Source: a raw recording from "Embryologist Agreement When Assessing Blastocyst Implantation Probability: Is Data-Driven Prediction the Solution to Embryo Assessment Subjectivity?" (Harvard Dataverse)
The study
Recordings of human IVF embryos, one per microwell, were graded for implantation probability by embryologists and by a model; three embryologists also gave morphology scores. There are no treatment or control groups. This embryo's grades and outcome are not given.

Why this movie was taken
It is one recording of the set, not chosen for what it shows. One living human embryo lies in a round culture microwell (EmbryoScope-type incubator, inferred). Grey is label-free transmitted light at one focal plane; the large ring is the well wall. No stimulus or treatment is recorded; insemination method and culture conditions are unknown. 481 frames, about 15 min apart, run from 0.6 to 120.6 h on the instrument's clock (zero not stated; inferred: insemination). Frame 100 = 25.3 h, 200 = 50.4 h, 300 = 75.3 h, 400 = 100.3 h. Pixel size is not recorded. Frames were resampled to even steps, so a few repeat; a later stretch with no embryo in view was cut. Compressed video, shrunk to 360 px, corner labels blanked, one fixed contrast, no registration. Abrupt whole-field changes of position, focus or brightness are probably from the instrument or dish handling.

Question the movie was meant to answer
How does this embryo's appearance change over the recording, and when does each change occur?

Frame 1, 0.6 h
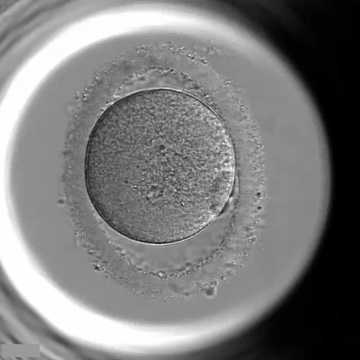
This is a single human egg at the very start of development, still one undivided cell. Its large, spherical ooplasm carries the maternal mitochondria, mRNA and protein that must run development until the embryo's own genome takes over, mainly around the four- to eight-cell stage in human embryos. The zona pellucida, a glycoprotein coat, encloses it and normally holds the blastomeres together until hatching. Here the zona is distinctly oval, so the round egg nearly touches it along the flanks and leaves wide perivitelline space at both ends; granular material lines its inner and outer faces, probably remnants of corona cell contacts.

No pronuclei are visible, as expected if sperm entry was under an hour ago: the egg would still be finishing meiosis II and decondensing sperm chromatin. A small flattened body wedged against the egg's flank may be the first polar body, though one focal plane cannot settle that. The cumulus is already gone, which so early suggests ICSI, but fertilization itself is not yet shown.

Normally, pronuclei would appear and fade within the first day, followed by cleavage, compaction and, around day 5, a blastocyst. The recording tests whether, and when, this embryo passes each step.

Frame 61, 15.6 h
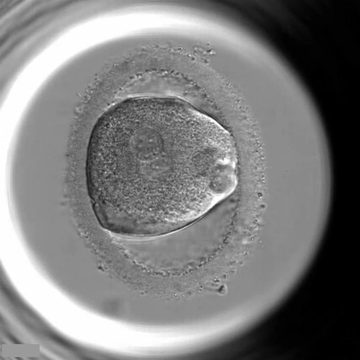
The egg has been activated and looks fertilized: it has completed enough of meiosis to build two pronuclei, so it is now a zygote. One pronucleus is faintly visible by about 9.6 h, two by about 12.4 h, and at 15.6 h they abut near the cell centre, with small nucleolar precursor bodies inside the clearer one. In human zygotes, microtubules from the sperm-derived centrosome draw the pronuclei together while each replicates its DNA; that is probably under way here.

The cortex changes too. The cell stays nearly round to about 7.6 h, then flattens, becoming angular by 10.6 h and pulling away from both zona ends, so the change accompanies pronuclear formation. Actomyosin tension is a likely cause, perhaps with some volume loss. A pale granule-poor margin suggests organelles have moved inward. The flank near the presumed polar body becomes pointed. Dim rounded profiles overlap that flank before 9 h, while the cell is still nearly round, and are sharp-edged by about 13 h, which fits polar bodies coming into focus better than blebs made by the flattening; second polar body extrusion itself is not resolved. No cleavage has begun.

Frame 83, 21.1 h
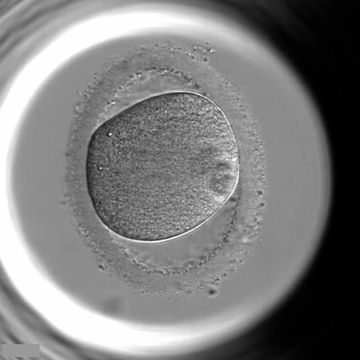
The zygote has entered its first mitosis. Its two pronuclei stay pressed together through 18.6 h, with nucleolar precursor bodies now conspicuous near their shared border, fade by 18.9 h and are gone by 19.1 h: the envelopes have probably broken down. In human zygotes, clustering chromatin with these bodies at the interface helps the spindle capture both parental genomes, though neither chromosomes nor spindle are visible here.

The cortex reorganizes at the same moment. Within about an hour, from 18.9 to 19.9 h, the angular cell becomes almost round, its granule-poor margin disappears and granules reach the edge again. Such tight coupling to pronuclear loss suggests mitotic rounding, driven by cortical tension and internal pressure, and argues that the earlier flattening was reversible rather than lasting damage. The rounded bodies persist beside the flank, which fits polar bodies better than transient blebs.

By 21.1 h one side has flattened and the cell has lengthened, possibly as anaphase reshapes the cortex before cytokinesis. No furrow is visible, so it remains one cell.

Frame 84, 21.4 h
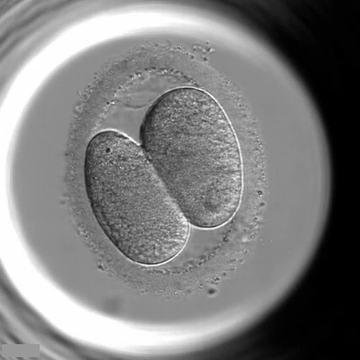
The zygote has completed its first cleavage, becoming two blastomeres within one 15-minute interval and about two to three hours after the pronuclei vanished. A continuous boundary now separates them, with deep notches at both ends. A contractile actomyosin ring, positioned by the anaphase spindle, probably drove this furrowing; neither ring nor spindle is visible, and one focal plane cannot show whether the final cytoplasmic bridge has been cut.

The notches lie on the side that had flattened by 21.1 h and on the side opposite, so that flattening was probably early furrowing, as suspected. The new boundary crosses the direction in which the cell had lengthened, as expected for a cut across the spindle axis.

The blastomeres look similar in size, with no obvious fragments. Both are elongated and spread into the formerly empty zona ends, probably because the narrow zona confines them. The presumed polar bodies leave only a dim shadow at one blastomere's flank, probably through shifting or defocus. A faint curved outline in the perivitelline space is unidentified. No interphase nuclei are visible yet.

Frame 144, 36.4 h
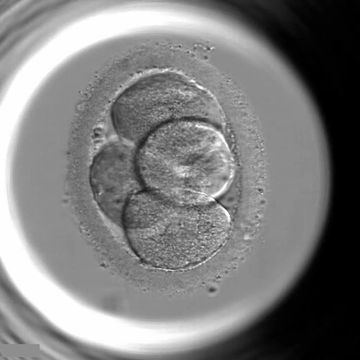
Both blastomeres have completed a second cleavage, giving four cells. Interphase nuclei come into view first, as round clearings with small inner bodies, in one blastomere by 26.4 h and in the other by 29.9 h; none is visible at 31.4 h, consistent with entry into mitosis. One blastomere has divided by 31.6 h and its sister by 32.9 h, so the second cycle took about 10 and 11.5 h. That near-synchrony, within about 1.3 h, suggests closely matched cell-cycle clocks, still driven largely by maternal products.

The cortex repeats the zygote's cycle in both blastomeres: by about 24 h each has a granule-poor margin and one is angular, then granules largely refill the edge as the cells round by 31.3 h. A dim rounded patch beside the angular end stays put through nuclear loss and division, so it is probably the polar bodies out of focus rather than a nucleus. On the opposite flank, small granular bodies with fine threads lie in the cleavage notch from 22.1 h, probably remnants shed at the first cleavage.

The daughters overlap at different depths, suggesting division planes at an angle to each other and a roughly tetrahedral packing; one focal plane cannot prove this. They look broadly similar in size, without obvious large fragments. Between 33.9 and 36.4 h the four cells barely move, consistent with interphase.

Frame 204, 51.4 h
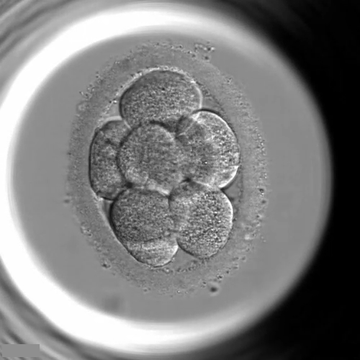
The embryo has gone through its third round of cleavage, from four cells to at least seven and probably eight, with one hidden behind the others. It keeps four cells through 42.4 h. At 42.9 h the cell at one zona end becomes abruptly smaller, probably because it has divided with its sister hidden, and the central cell rounds up. The central cell has split by 43.6 h, the cell at the opposite end by 44.6 h, and the flank cell has shrunk by 45.4 h. The visible divisions therefore fit within about 2.5 to 3 h, after a cycle of about 11 to 12 h, so the clocks remain well matched. The daughters are smaller because cleavage partitions the egg's cytoplasm without growth.

Until it rounded, the central cell overlay a Y-shaped junction, probably where its three neighbours met beneath it; this strengthens the tetrahedral reading.

From 46.4 to 51.4 h the cells barely change, consistent with interphase. Their outlines remain rounded and distinct, so compaction has not begun. In human embryos the major genome activation falls around this stage, but it cannot be seen here.

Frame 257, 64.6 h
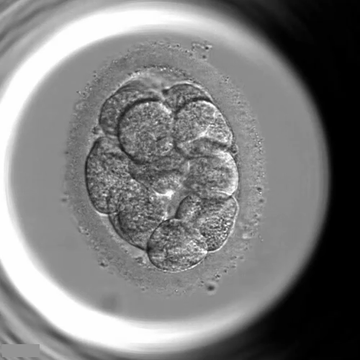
The embryo has entered its fourth round of cleavage after a long interphase. Through 60.1 h the same cells only slide and reshape against one another. The central cell gives way to two smaller ones between about 61.4 and 62.3 h, its sister divides by 62.9 h, and by 64.6 h the large cell at one zona end and several neighbours have also been replaced by smaller cells. About 11 to 13 cells can now be made out, though overlap prevents an exact count or a reliable lineage.

For the central pair this cycle took about 18 to 19 h, against about 11 to 12 h for the one before. Slower cycles around this stage are known in human embryos, as gap phases lengthen and control shifts toward the embryo's own genome; that shift is not visible here. Divisions are also spread over at least 2 to 3 h, no tighter than in the previous round.

The new cells remain rounded with clear notches, and a narrow gap persists among them, so compaction is not established. Blurred central borders probably reflect overlap at different depths. A small lobe beside one cell could be a partly hidden blastomere or a fragment.

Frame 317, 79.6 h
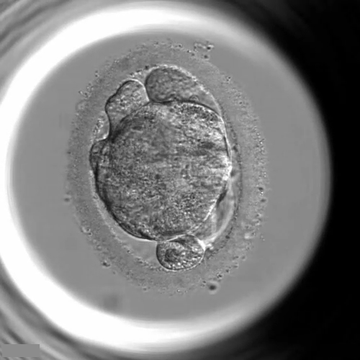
The embryo has compacted into a morula, then left several cells or cell pieces outside it. At 67.1 h the blastomeres are still outlined but the gap among them has closed. By 69.6 h their borders have largely disappeared, and the mass stays elongated and lobed through 74.6 h. Waists set off the ends at 77.1 h, and by 79.6 h the central mass is nearly round and separate.

In human embryos, E-cadherin holds cells together while actomyosin tension at their outer surfaces pulls them into a ball, and weakly contractile cells can be left out. That probably explains both events here. The large lobe at one end has shrunk to a small rounded body, so part of it was probably drawn in.

The outside bodies lie at both zona ends and along one flank; some could be fragments. Exclusion is often linked to chromosomal errors, untested here. A pale, thin-walled outline beside the mass is unidentified. No blastocoel is visible.

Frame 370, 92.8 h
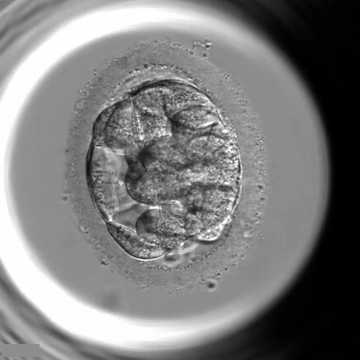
The embryo has begun to cavitate, turning from morula to early blastocyst. First the compacted mass drew most of the outside cells back in: the flank bodies are no longer separate by 81.8 h, the cell at one zona end spreads into a cap that blends in by 86.1 h, and the one at the other end is drawn in by about 87.5 h. The earlier exclusion was therefore largely temporary, probably reversed by renewed adhesion and spreading, which weakens the link to chromosomal errors.

Cell borders return by about 87.6 h. A small clear space opens between cells beside the outer wall by about 89.6 h, enlarges through 90.6 h and extends along one flank by 92.8 h, bounded outside by a thin, stretched cell layer. In mammalian embryos, Na⁺/K⁺-ATPase draws water inward while tight junctions seal the outer cells; that probably drives this blastocoel.

An oval cell still protruding at 88.3 h flattens into the outer wall by 92.8 h, consistent with joining the trophectoderm. Some small material remains outside. The inner cell mass cannot yet be distinguished, and the zona has not clearly thinned.

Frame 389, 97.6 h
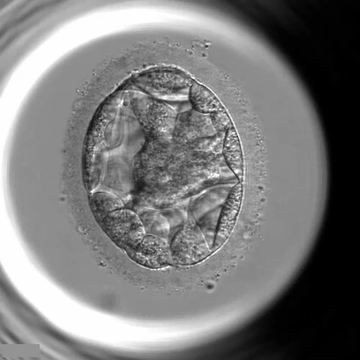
The early blastocyst is enlarging its cavity and expanding to fill the zona. The flank space opened first, but at 93.6 h granular cells largely occupy it while fluid shows nearer one zona end. From 95.1 h the two regions look connected, and by 97.6 h clear pockets also lie at the other end and along the opposite flank. Fluid may have shifted between pockets, or cells moved across the focal plane; the outline never visibly shrinks. In mouse embryos, small lumens merge as pressure opens cell contacts, and a similar process is plausible here, with thin partitions still crossing the spaces.

The embryo lengthens by roughly 15%, closing the perivitelline gap without clearly stretching the zona. Several outer cells flatten into a wall, consistent with trophectoderm under pressure. Near one end, an elongated wall cell at 96.8 h gives way to rounded cells, possibly by division. The central mass, still tethered to the wall, is a candidate inner cell mass, but overlap prevents certainty.

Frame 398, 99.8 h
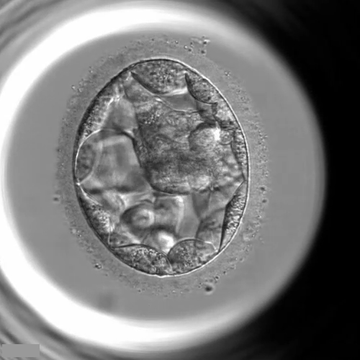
The blastocyst is now expanding against its shell. Pumped fluid is probably raising cavity pressure faster than cell contacts leak, and the embryo widens by about 8% and lengthens by about 6%, most visibly after 98.6 h. Specks on opposite outer flanks of the zona move apart and the coat narrows beside the embryo, so the zona is now being stretched and is starting to thin.

The cells that were rounded at one end flatten into the wall by 98.1 h, erasing the notches in the outline. Respreading after division fits this and supports the earlier suggestion, though rising pressure alone could also flatten them.

The central mass gathers into a compact block with a smooth, sharp face toward the fluid by 99.6 h, while staying broadly attached along one flank. This strengthens its candidacy as inner cell mass; adhesion and surface tension probably tighten it. A rounded profile appears in it at 99.8 h, either a cell or a small fluid pocket. Thin partitions still cross the cavity, so the pockets have not clearly merged.

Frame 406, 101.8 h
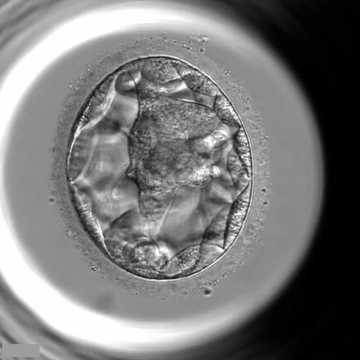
The blastocyst keeps expanding, and its zona keeps yielding: the embryo widens by about 7% and lengthens by about 3%, while specks on the outer zona separate less than this, so the coat is thinning further. Fluid entry probably still outpaces leakage. Wall cells at both flanks draw out into thinner sheets, consistent with trophectoderm stretched by pressure.

The candidate inner cell mass is partly separating from the flank wall. The rounded profile elongates from 100.6 h into a cleft-like space beside that wall, which favours fluid over a cell, though a small rounded body lies at its outer end by 101.6 h. The mass's smooth face lasts to about 101.1 h; then a granular, tapering extension and a thin strand reach toward the far end. They may be stretched remnants of cell contacts, or structures shifting into focus.

At one end, the domed wall cell gives way around 101.1 h to smaller, rounded profiles, possibly daughters. A rounded, granular body appears at the other end by 101.6 h; division, shedding or movement could explain it.

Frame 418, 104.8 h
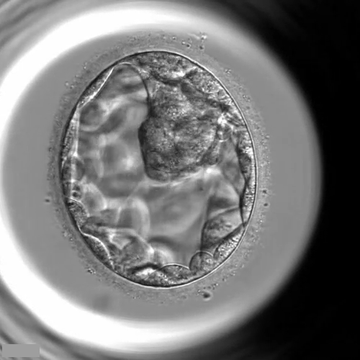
The blastocyst is gathering its candidate inner cell mass into a compact clump at one shoulder of the cavity. The tapering extension shortens through 103.3 h to a small point at 103.8 h and is gone by 104.3 h, while the strand to the far wall fades, leaving a rounder, sharp-edged mass. Loss of tethers, adhesion and cortical tension probably drive this. The mass also closes up against the nearby wall, so the cleft there shrinks; the partial separation noted earlier did not last. This asymmetry is how polar and mural trophectoderm normally become distinct.

The embryo grows about 5% in both axes and the zona thins further, so fluid still accumulates. The cavity looks more continuous, and its blurred polygonal network may be mostly borders of wall cells seen face-on, rather than partitions as I suggested earlier.

At the end opposite the mass, rounded cells at 102.8 h flatten into the wall while smaller rounded profiles appear beside them, consistent with continuing trophectoderm division and respreading, though no mitosis is resolved.

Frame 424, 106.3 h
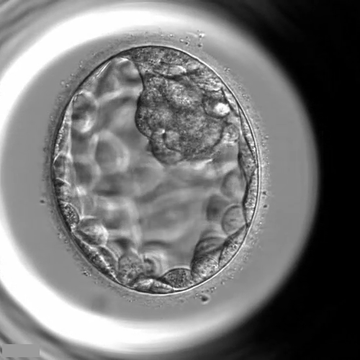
The blastocyst is packing its candidate inner cell mass more tightly against one shoulder while the cavity keeps growing. The mass's free edge is smooth and blunt until about 105.3 h, comes to a point by 105.8 h, then pulls back toward the wall by 106.3 h, leaving rounded bulges that look like individual cells. Loss of a remaining tether, with contraction and adhesion inside the mass, probably explains this; the point may have been where the tether pulled, although a turning mass could look similar. A bright pocket becomes more distinct between the mass and the neighbouring wall, either trapped fluid or a vacuole.

The embryo gains about another 5% in both axes, but specks on opposite sides of the zona separate only about 2%, so the coat keeps thinning. Along the flank away from the mass, a tented fold in the wall gives way to rounded profiles by 106.3 h, perhaps trophectoderm cells detaching from a stretched contact or dividing. The blurred rounded outlines across the cavity hold their positions, supporting their reading as wall cells seen face-on. There is no breach or hatching.

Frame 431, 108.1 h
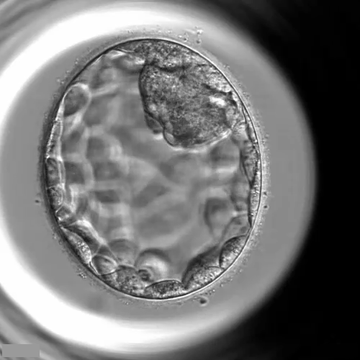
The blastocyst is still expanding while its candidate inner cell mass rounds up and presses against the shoulder wall. The embryo widens by about 6% and lengthens by about 5%, but specks across the zona separate only about 2%, so the coat continues to thin as fluid accumulates.

In the mass, the bulging cell outlines blur together into a shorter, smoother-faced clump, probably through adhesion and cortical tension. The bright pocket beside the wall narrows to a slit, favouring squeezed fluid over a vacuole. From 107.6 h a clear, rounded swelling and small bodies stand out at the mass's free corner; these could be blebs, a loosely attached cell, or cell remnants.

A dark speck drifts toward the mass between 106.8 and 107.6 h. If it lies in the blastocoel, its free passage supports one continuous cavity rather than partitioned pockets.

At the flank opposite the mass, a domed wall cell persists to 107.8 h, then becomes drawn out and angular by 108.1 h beside new rounded profiles. Trophectoderm stretching or division could explain this. There is no breach.

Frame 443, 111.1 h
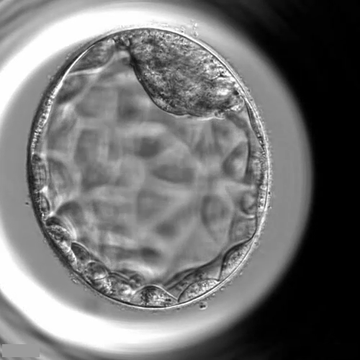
The blastocyst keeps expanding without speeding up, and its candidate inner cell mass spreads against the shoulder wall. Over 3 h the embryo widens by about 9% and lengthens by about 7%, slightly slower per hour than before, but specks on opposite flanks of the zona now separate by about 6%. The coat's outer face therefore moves out more nearly with the embryo, so stretching increasingly adds to thinning, as expected if pumped fluid still outpaces leakage. No breach is visible.

The mass loses the small bodies at its free corner by about 109.1 h and its blunt point by 110.1 h, becoming a smooth-faced lens that protrudes less into the cavity. Adhesion to the overlying trophectoderm and tension from the stretching wall probably flatten it, though rotation could contribute. The free-corner bodies were either absorbed or moved out of focus. At the mass's other corner, beside the wall, a rounded vacuole-like body stands out by 109 h and a second by 110.4 h, perhaps extruded or loosely attached cells.

The domed wall cell on the opposite flank flattens, consistent with trophectoderm being stretched. Toward the far end, an elongated wall cell gives way to rounder profiles by 110.6 h, possibly through division or sliding. Face-on wall cells now form a broader polygonal sheet, further supporting an undivided cavity.

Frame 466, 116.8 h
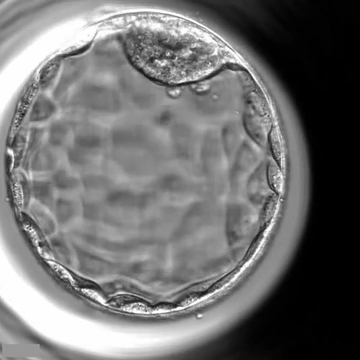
The blastocyst is now strongly expanded, and whether it is starting to hatch is uncertain. It widens by about 17% and lengthens by roughly 8%, becoming rounder without visible collapse, and specks on opposite flanks of the zona separate by about 13%. Fluid pressure is thus stretching an already very thin coat. By 115.8 h a small, clear rounded body appears outside the shoulder beside the inner cell mass; by 116.8 h a broader, lower outline lies there and the nearby wall bends inward. Trophectoderm herniating through a zona gap is possible, but no continuity with the wall is visible, material stuck to the coat fits as well, and glare from the well wall hides any breach.

Domed wall cells flatten into low bulges joined by thin sheets, as expected for trophectoderm under tension. The inner cell mass contracts along the wall into a more compact clump, leaving a ledge of wall tissue beside it. The two small rounded bodies at its wall-side corner stand out further by 112.1 h, a third shows on its face around 112.9 h, and two persist on the free face, probably extruded, perhaps dying, cells. They were already present at that corner, so they say nothing about the fate of the bodies lost from the opposite one.

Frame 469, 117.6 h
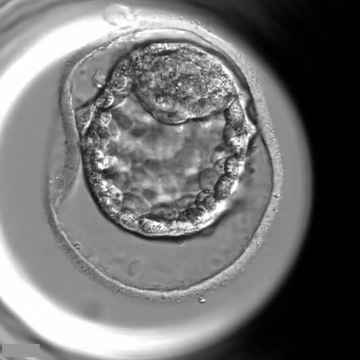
The blastocyst is collapsing: its wall has probably leaked, letting pressurised blastocoel fluid escape faster than pumping can replace it. The embryo narrows slightly by 117.1 h and by about 12% by 117.3 h, with the zona recoiling alongside it. Shrinkage then accelerates, and by 117.6 h both axes have lost over a third, implying roughly three-quarters of the volume if depth shrank similarly. The zona thickens as its stretch is released, so much of its thinning was elastic. It now stands away from the embryo, with one flank buckled inward near a remaining contact.

Trophectoderm cells shorten and bulge into a beaded wall, as expected when tension is lost, and the inner cell mass becomes rounder. Rupture or opened junctions, perhaps during a division, could cause the leak, but no hole is visible. Human blastocysts often collapse and re-expand, so this need not mean death.

The clear body outside the shoulder stays there while the wall withdraws, with no visible connection, so my herniation reading is now weaker; it could be a detached piece or outside material.

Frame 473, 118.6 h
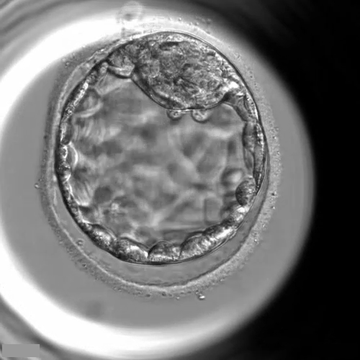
The blastocyst is re-expanding, so whatever leaked has probably resealed and ion-driven fluid entry again exceeds loss. Recovery is already visible by 117.8 h, mainly in length, and width grows fastest between 117.8 and 118.3 h; by 118.6 h the embryo has gained nearly a fifth in both axes, or roughly 70% in volume if depth changed similarly. Refilling within an hour argues against lasting rupture or immediate death, although across IVF cohorts spontaneous collapse goes with fewer euploid blastocysts and lower pregnancy rates (PMC10546075). Little resistance from the slack wall and zona may help.

The trophectoderm's beaded flank cells flatten back into thin sheets, while those at the far end stay plump beside the remaining perivitelline gap. The zona's buckled flank smooths as the embryo presses outward, but its overall size barely changes, so it is not yet being restretched.

The inner cell mass broadens against the wall. Two small rounded bodies reappear on its free face, apparently those seen before collapse, suggesting they remained attached. The clear outside body still lacks a visible connection to the embryo.

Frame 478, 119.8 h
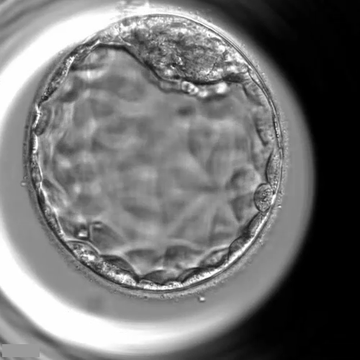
The blastocyst has re-expanded enough to load its zona again, so the resealed trophectoderm is holding pressure and fluid entry still exceeds leakage. The embryo gains about 20% in width and 18% in length, or roughly 70% in volume if depth changed similarly. It first closes the far-end perivitelline gap by 118.8 h and changes little to 119.1 h. From 119.3 h, specks on opposite flanks of the zona move apart, by about 9% overall, and the coat thins. The slack shell thus resisted little until contact, and its renewed stretching supports an elastic recoil during collapse.

Plump far-end trophectoderm cells flatten into low bulges, although one granular flank cell stays rounded, perhaps before division. The inner cell mass becomes shallower against the wall, probably drawn out by tension. A third body appears on its free face by 118.8 h; by 119.8 h these bodies look irregular, through deformation, breakdown or a focus shift.

The outside body moves outward with the zona, favouring attached material; hatching remains unproven.

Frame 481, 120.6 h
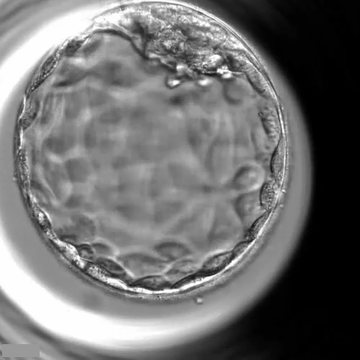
The recording ends with the blastocyst still re-expanding inside its zona, so the trophectoderm continues to hold pressure while fluid entry exceeds leakage. Both embryo axes gain about 5-8%, but specks on opposite flanks of the zona separate only about 4-5%, so the coat is again stretching and thinning.

The granular flank cell stays rounded to 120.3 h and is only somewhat flatter in the last frame, without visible daughters. Tension may be starting to spread it, like its neighbours, but whether it was about to divide stays open. Far-end wall cells also change profile, and a small bright body there disappears by 120.3 h, perhaps shed, broken down or out of focus.

The inner cell mass stays attached, but its free face becomes ragged from 120.1 h, fastest by 120.3 h, as the bright bodies there separate and reshape. Surface cells may be loosening or dying as the mass is stretched, though a focus change could exaggerate this. The outside body has left view, so this movie establishes expansion, collapse and recovery, but not hatching.

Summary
The embryo first partitions the egg's cytoplasm by cleavage, then uses adhesion, contractility and probably ion-driven fluid transport to build a blastocyst. Two pronuclei were visible by about 12.4 h and gone by 19.1 h, and the first cleavage was complete at 21.4 h. Near-synchronous rounds gave four cells between 31.6 and 32.9 h and at least seven, probably eight, between 42.9 and 45.4 h. After a longer cycle of about 18 h, division resumed at about 61.4 to 62.3 h. Borders largely disappeared by 69.6 h as the embryo compacted, and cells left outside the mass at 79.6 h were mostly drawn back in by about 87 h. A cavity opened by about 89.6 h. Its expansion flattened the trophectoderm and, from about 99 h, stretched and thinned the zona, while a candidate inner cell mass gathered at one shoulder by 104.8 h. The blastocyst collapsed from about 117.1 to 117.6 h, began refilling by 117.8 h, restretched its zona from 119.3 h and was still expanding at 120.6 h.

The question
The movie answers the question clearly for the main stages and partly for the details. The frames show an undivided egg (0.6 h), two pronuclei (12.4–18.6 h), two cells (21.4 h), four cells (32.9 h), about eight (45.4–60.1 h), compaction (67.1–69.6 h), cavitation (89.6–92.8 h), zona stretching (99.8 h), a compact inner cell mass candidate (104.8–111.1 h), and collapse with recovery (117.1–120.6 h). Times can be no finer than the 15-minute spacing, and gradual changes have no sharp onset. Second polar body extrusion, exact cell counts beyond eight, lineage and mitoses within the trophectoderm are unresolved in one focal plane. Hatching was not established, and implantation potential cannot be judged from this movie.

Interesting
Temporary exclusion: several cells or fragments sat outside the morula at 79.6 h, and most had rejoined by about 87 h. Uneven contractility or adhesion could explain this. I am fairly sure they rejoined, but not of their fate. Membrane labelling with three-dimensional imaging, then single-cell chromosome analysis, would test whether they are abnormal and what they become.

Fast collapse and refilling: the blastocyst lost perhaps three-quarters of its volume in about half an hour, and the zona recoiled with it. This suggests a transient junctional leak and an elastic shell. The collapse is certain, the cause is not. Collapse occurs in roughly a third of human IVF blastocysts and is associated with poorer outcome on average (PMC10546075), which does not decide this embryo's case. Junction imaging with a fluid-phase dye, and Na⁺/K⁺-ATPase inhibition during refilling, would test it.

Cortical cycle: the zygote became angular with a granule-poor margin as its pronuclei formed, then rounded within about an hour of losing them; both two-cell blastomeres partly repeated this. Cell-cycle control of actomyosin is plausible, with moderate confidence. Live actin and myosin reporters alongside cell-cycle markers would test it.

